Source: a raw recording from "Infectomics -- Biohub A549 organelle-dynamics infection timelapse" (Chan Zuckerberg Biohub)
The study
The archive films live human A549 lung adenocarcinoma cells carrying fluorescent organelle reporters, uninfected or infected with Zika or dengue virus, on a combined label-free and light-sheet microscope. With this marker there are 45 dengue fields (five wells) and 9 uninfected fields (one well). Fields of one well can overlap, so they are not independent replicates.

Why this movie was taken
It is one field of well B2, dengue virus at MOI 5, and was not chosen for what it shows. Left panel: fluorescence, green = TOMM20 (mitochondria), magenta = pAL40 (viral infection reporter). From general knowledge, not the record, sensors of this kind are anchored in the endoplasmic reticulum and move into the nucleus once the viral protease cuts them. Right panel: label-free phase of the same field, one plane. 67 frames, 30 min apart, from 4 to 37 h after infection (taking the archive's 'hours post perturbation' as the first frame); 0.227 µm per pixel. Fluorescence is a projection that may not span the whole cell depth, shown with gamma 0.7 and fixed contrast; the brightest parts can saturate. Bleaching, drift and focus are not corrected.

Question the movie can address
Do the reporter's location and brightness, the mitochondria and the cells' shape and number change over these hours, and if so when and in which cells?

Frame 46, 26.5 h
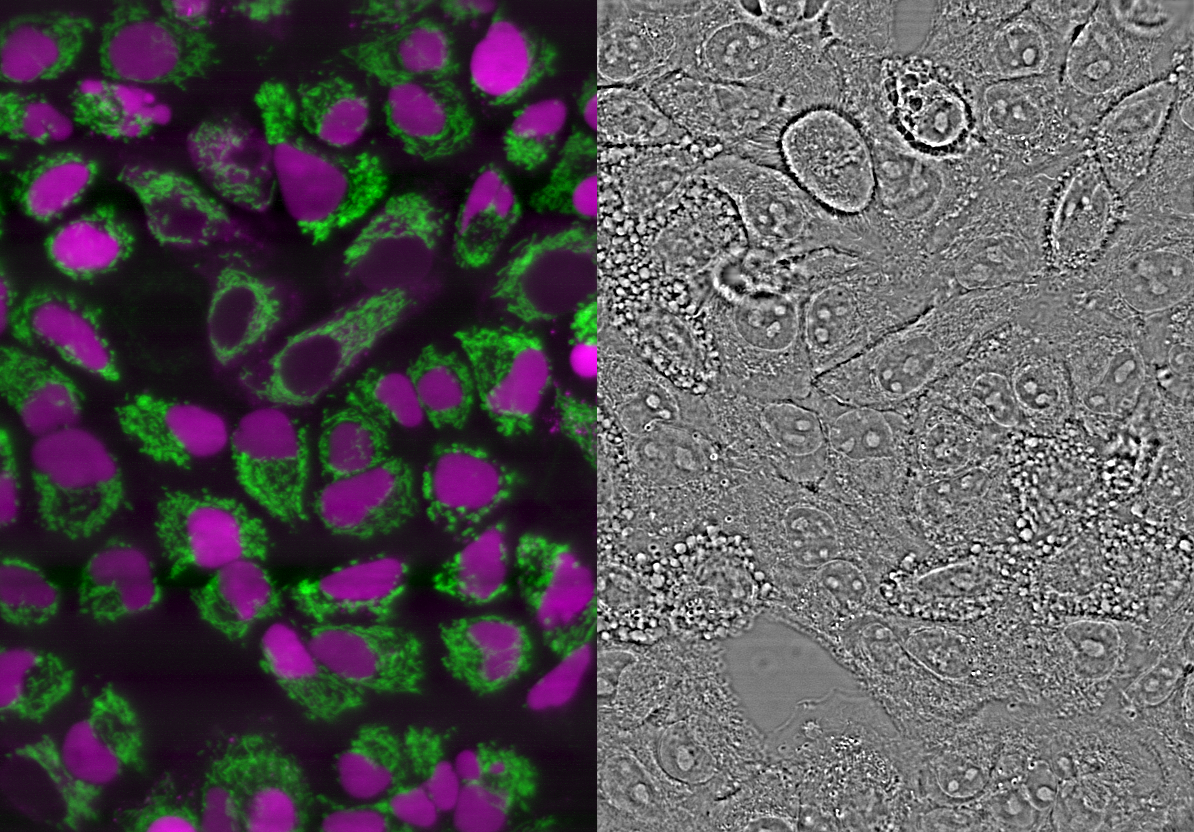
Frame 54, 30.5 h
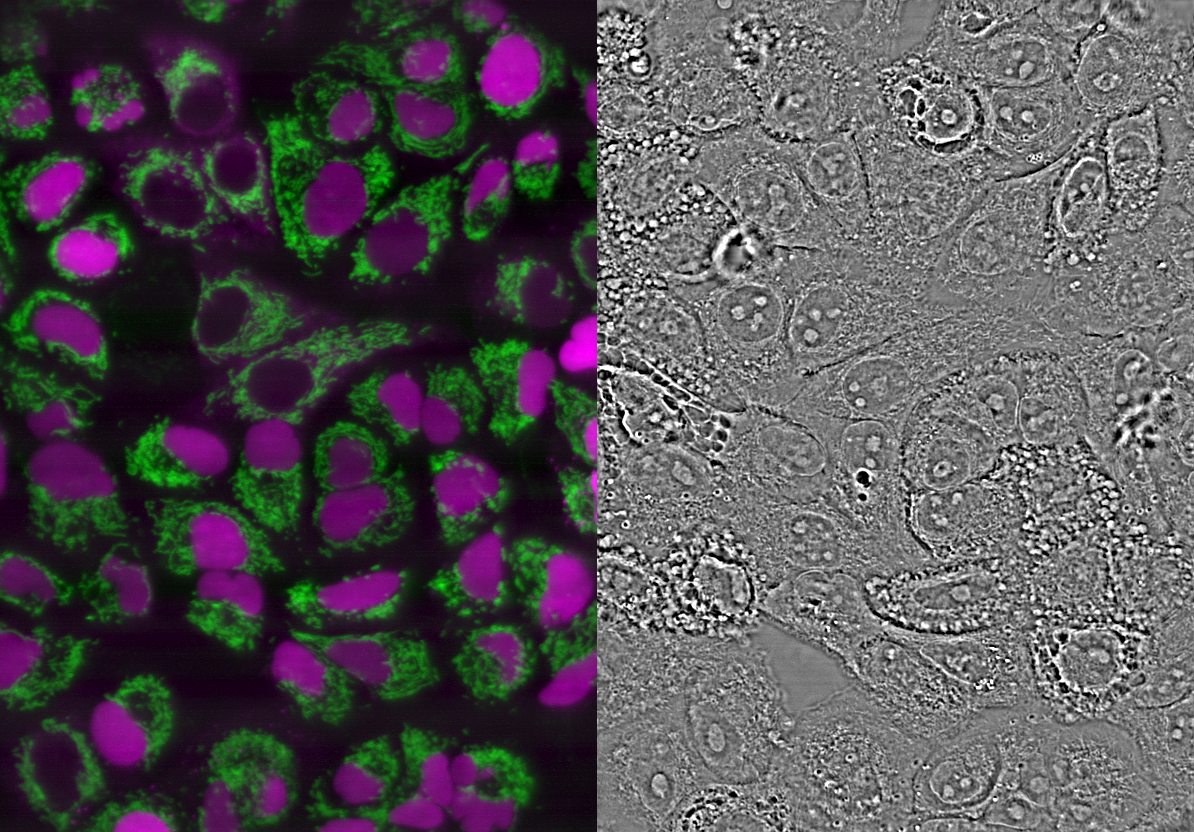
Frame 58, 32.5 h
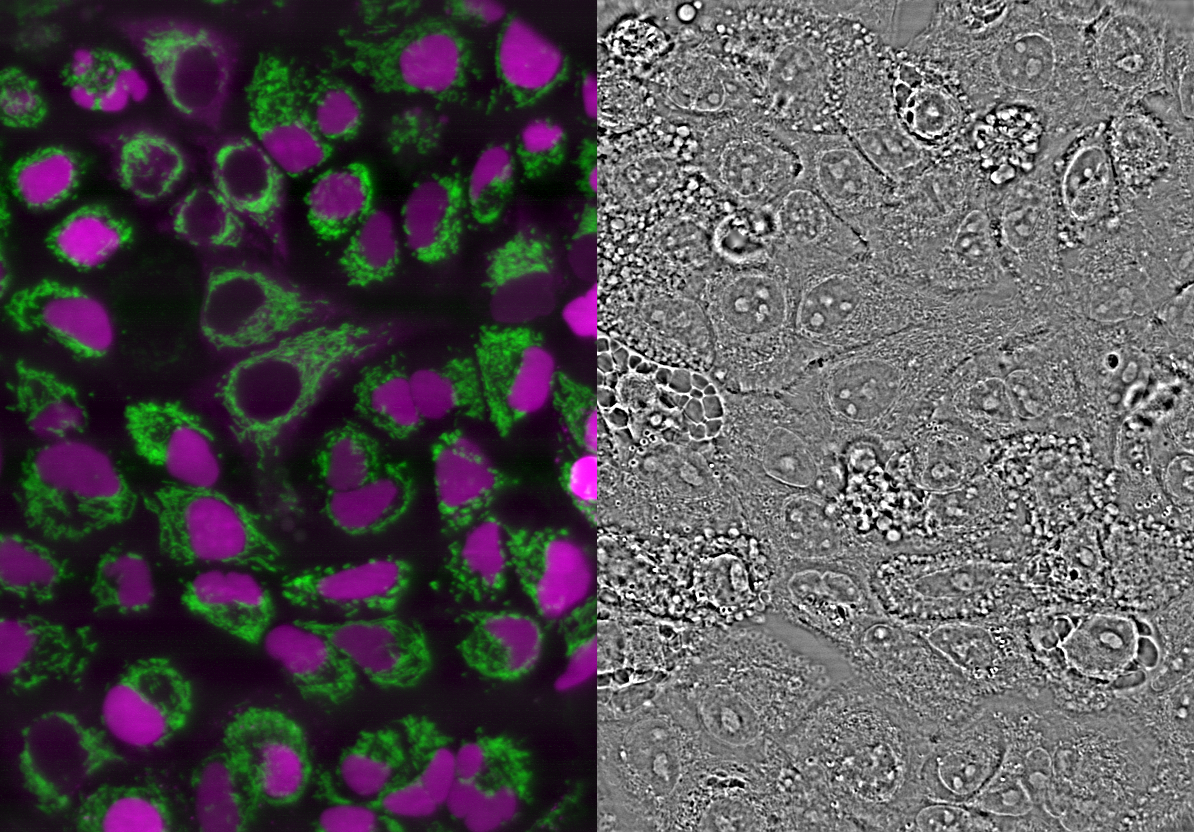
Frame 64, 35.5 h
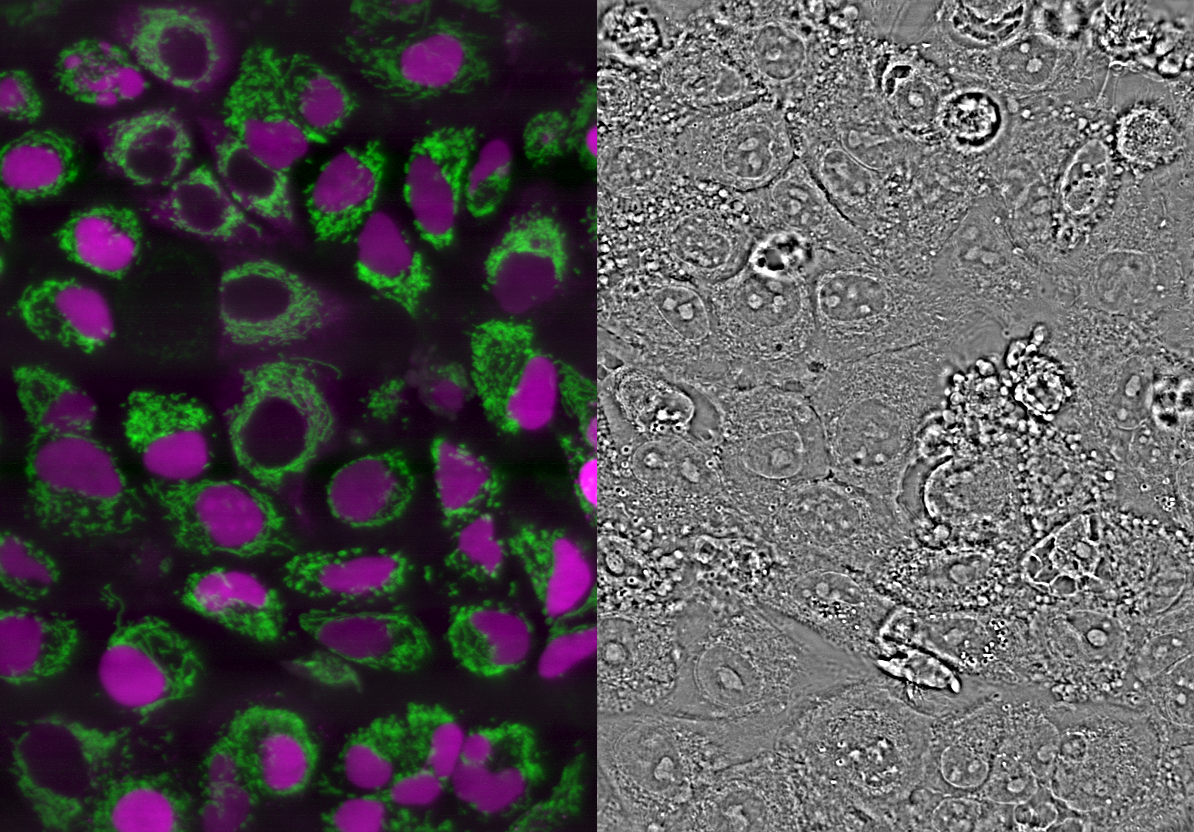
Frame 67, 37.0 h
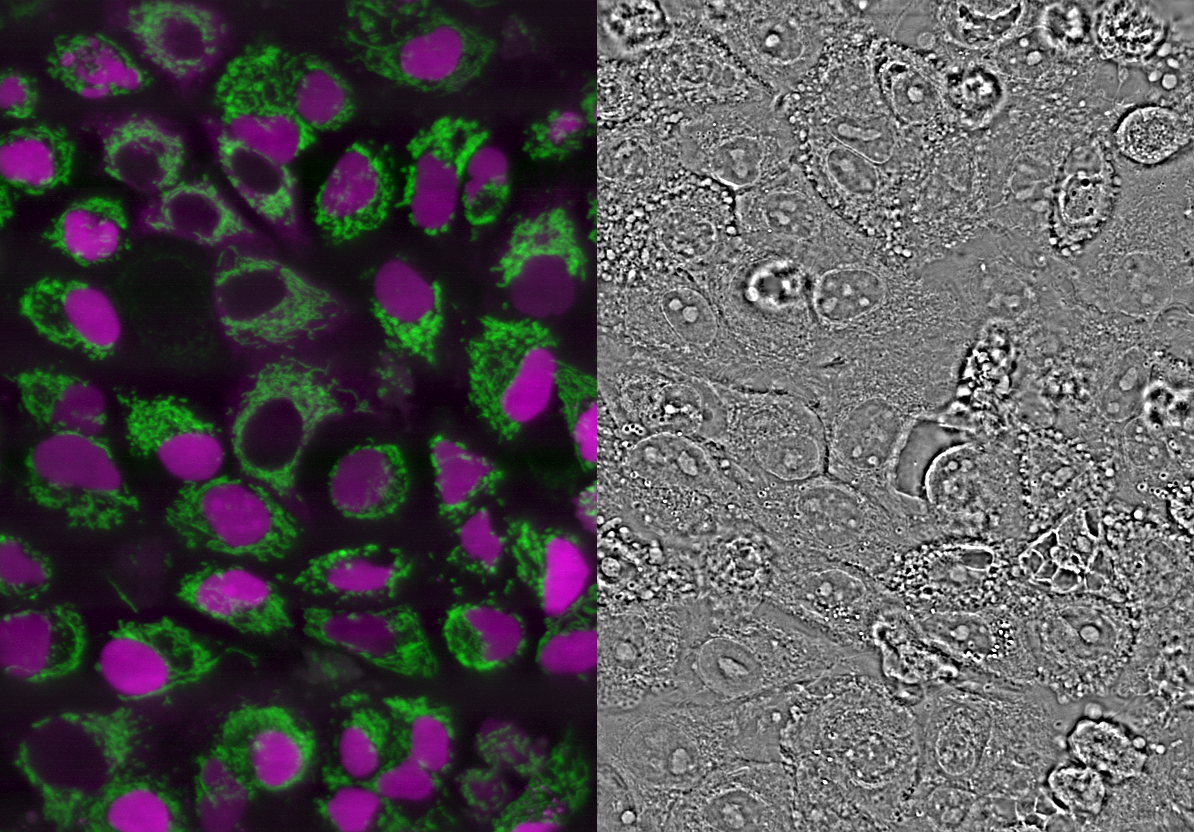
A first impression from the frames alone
The two late reporter conversions fall within one sister pair. Seen: the upper-central cell gains nuclear pAL40 from about 26.5 h without rounding. The right-margin cell divides near 30 h and a daughter gains slowly to 37 h. Traced back, the two cells are probably sisters born at 7.5 h, while the other two dark pairs show no comparable gain. Inference: the delay may be inherited, as if their mother carried a few slowly replicating genomes shared at division. Alternatively, both met progeny virus because they sit near filled cells. It also shows that the sensor probably works in this branch, which weakens a defective-sensor explanation for the related dark cells.

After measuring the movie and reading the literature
Two sister cells show late dengue-sensor change, unequally
Of six traced cells whose dengue sensor was still outside the nucleus at 20 h, one later switched fully and its sister rose only slightly; with so few pairs this could be chance, and inherited delay is not shown.

The tests that would decide inheritance, namely viral RNA, an entry block and many sister pairs against matched neighbours, cannot be run on these files, and the count available is compatible with chance. What remains is a description.

In this dengue-infected field most nuclei hold the pAL40 sensor by about 20 h, but three traced sister pairs keep it in the cytoplasm. The reader proposed that the only two of these to change late are sisters. The kinship is right: one cell rounds at 7.0 h, two daughters are present at 7.5 h, and both can be followed onward. One of six cells then converts fully. In this left daughter the nuclear-to-cytoplasmic ratio goes from 0.35 at 13-16 h to 1.9 at 27-29.5 h while it stays flat; it divides at 31.5 h and both its daughters reach 5-8. The sensor therefore works in that lineage; its kinship to the other dark pairs was not traced. The right daughter is weak: its nucleus is flat from 20 h until division near 30 h, its ratio nears one because the cytoplasm fades, and its visible daughter ends at 1.35. A cell from another dark pair (U2a) also gains nuclear signal without converting, so that rise is not decisive.

Across seven dark sister pairs in four infected fields, 3 of 14 cells convert fully. Both sisters do so in one pair, in B4, about five hours apart after birth at about 15 h. Four pairs stay dark, two of them in B3. In A3 one sister rises slightly. Random placement would give at least one complete pair 23% of the time. A4's one dark cell stays dark, and uninfected cells showed no filled nuclei at the times viewed.

The plainest account is slow or late infection with ordinary variation, where sisters may share state and exposure. Progeny from filled neighbours is a real rival for the main pair, which starts at 26-27 h, and fits B4's first sister at 20 h less well; that rests on general dengue timing.

The images are a projection with gamma, a black point and no bleaching correction. Overlying ER, clipping and fading could produce the right daughter's small change; they cannot easily produce a uniformly filled nucleus as in the left daughter. Half-hour sampling and choosing pairs by eye limit the counts.

The nearest paper opened tracks a similar sensor with onset near 8 h and half-maximum near 14 h per cell, without lineages in the passages read. New here is only the description of these late pairs.

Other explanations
1. Second-round infection by progeny from filled neighbours (about 30%). For: L converts at 26-27 h, long after many neighbours filled, beside a filled nucleus. Against: other dark cells with filled neighbours stay dark; B4's first sister at 20 h is early for it, but that rests on general knowledge of dengue timing. Not excluded. The deciding test, blocking entry after round one, cannot be run on these files.
2. Only L converts; R/Ra is cytoplasmic fading, overlapping ER in the projection, or post-mitotic redistribution (about 25%; can hold together with either origin of L). For: R flat from 20 h to division; Ra only 1.35; U2a's nucleus also rises; an A3 daughter rises from about 0.7 to 1.2 partly by fading. Against: Ra's nucleus gains about 30% while its cytoplasm is stable.
3. Inheritance of a few genomes split at division (about 15%, a sub-case of the best explanation). For: B4 pair, shared early drift. Against: unequal outcome, chance level of pairing, no viral RNA measured.
4. Defective sensor: excluded for L and its two daughters only; not excluded for the unrelated C and U lines, so the reader's inference about 'related dark cells' is not supported, since no kinship with them was traced.

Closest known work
Nearest opened: PMC9640912 (passages): ER-anchored flavivirus protease reporter, U2OS, dengue MOI 10, 20-min frames for 20 h; nuclear translocation from about 8 h, half-maximum at about 14 h on average, fitted cell by cell (n=23). Same: sensor type, virus, single-cell onset. Differs: ends near 24 h; passages read have no lineages or late converters. Left as new: only the description of one unequal late sister pair here and one full pair in B4.
PMC5676043 (passages): HSV-1 live imaging; cell-cycle stage helps predict onset and 70% of dividing cells show no further viral expression after mitosis. Same: division and cell state shape onset. Differs: nuclear DNA virus; no sister pairs in passages read.
PMC6299096 (abstract only): sister cells share fate under cisplatin, not through proximity. Differs: no virus.
PMC5671993 (abstract only): HSV-1 onset varies by more than 3 h between cells. Differs: no sisters.
PMC6146703 (abstract only): incoming adenovirus genomes pass to daughters on chromatin. Differs: DNA virus with tethering.

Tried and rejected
Ratio above 1 as proof of conversion: rejected for R, because fading alone brings it there and uninfected tracks, partly slipped, reached 1.04-2.0. 'All dark controls lose nuclear signal': rejected, U2a rises. Lower-left cells of the main movie as a discordant sister pair: they are not sisters; the filling cell's own sister, born at frame 16, also fills. R's peak at frames 14-16, and probably the A3 mother's brief early peak: read as material over the nucleus or misplaced sampling, not conversion; checked by eye only for R. Dark bands as cause of L's gain: rejected by background subtraction. Not done: full lineage census, blinded pair choice, neighbour-matched non-sister comparison, entry block, viral stain.

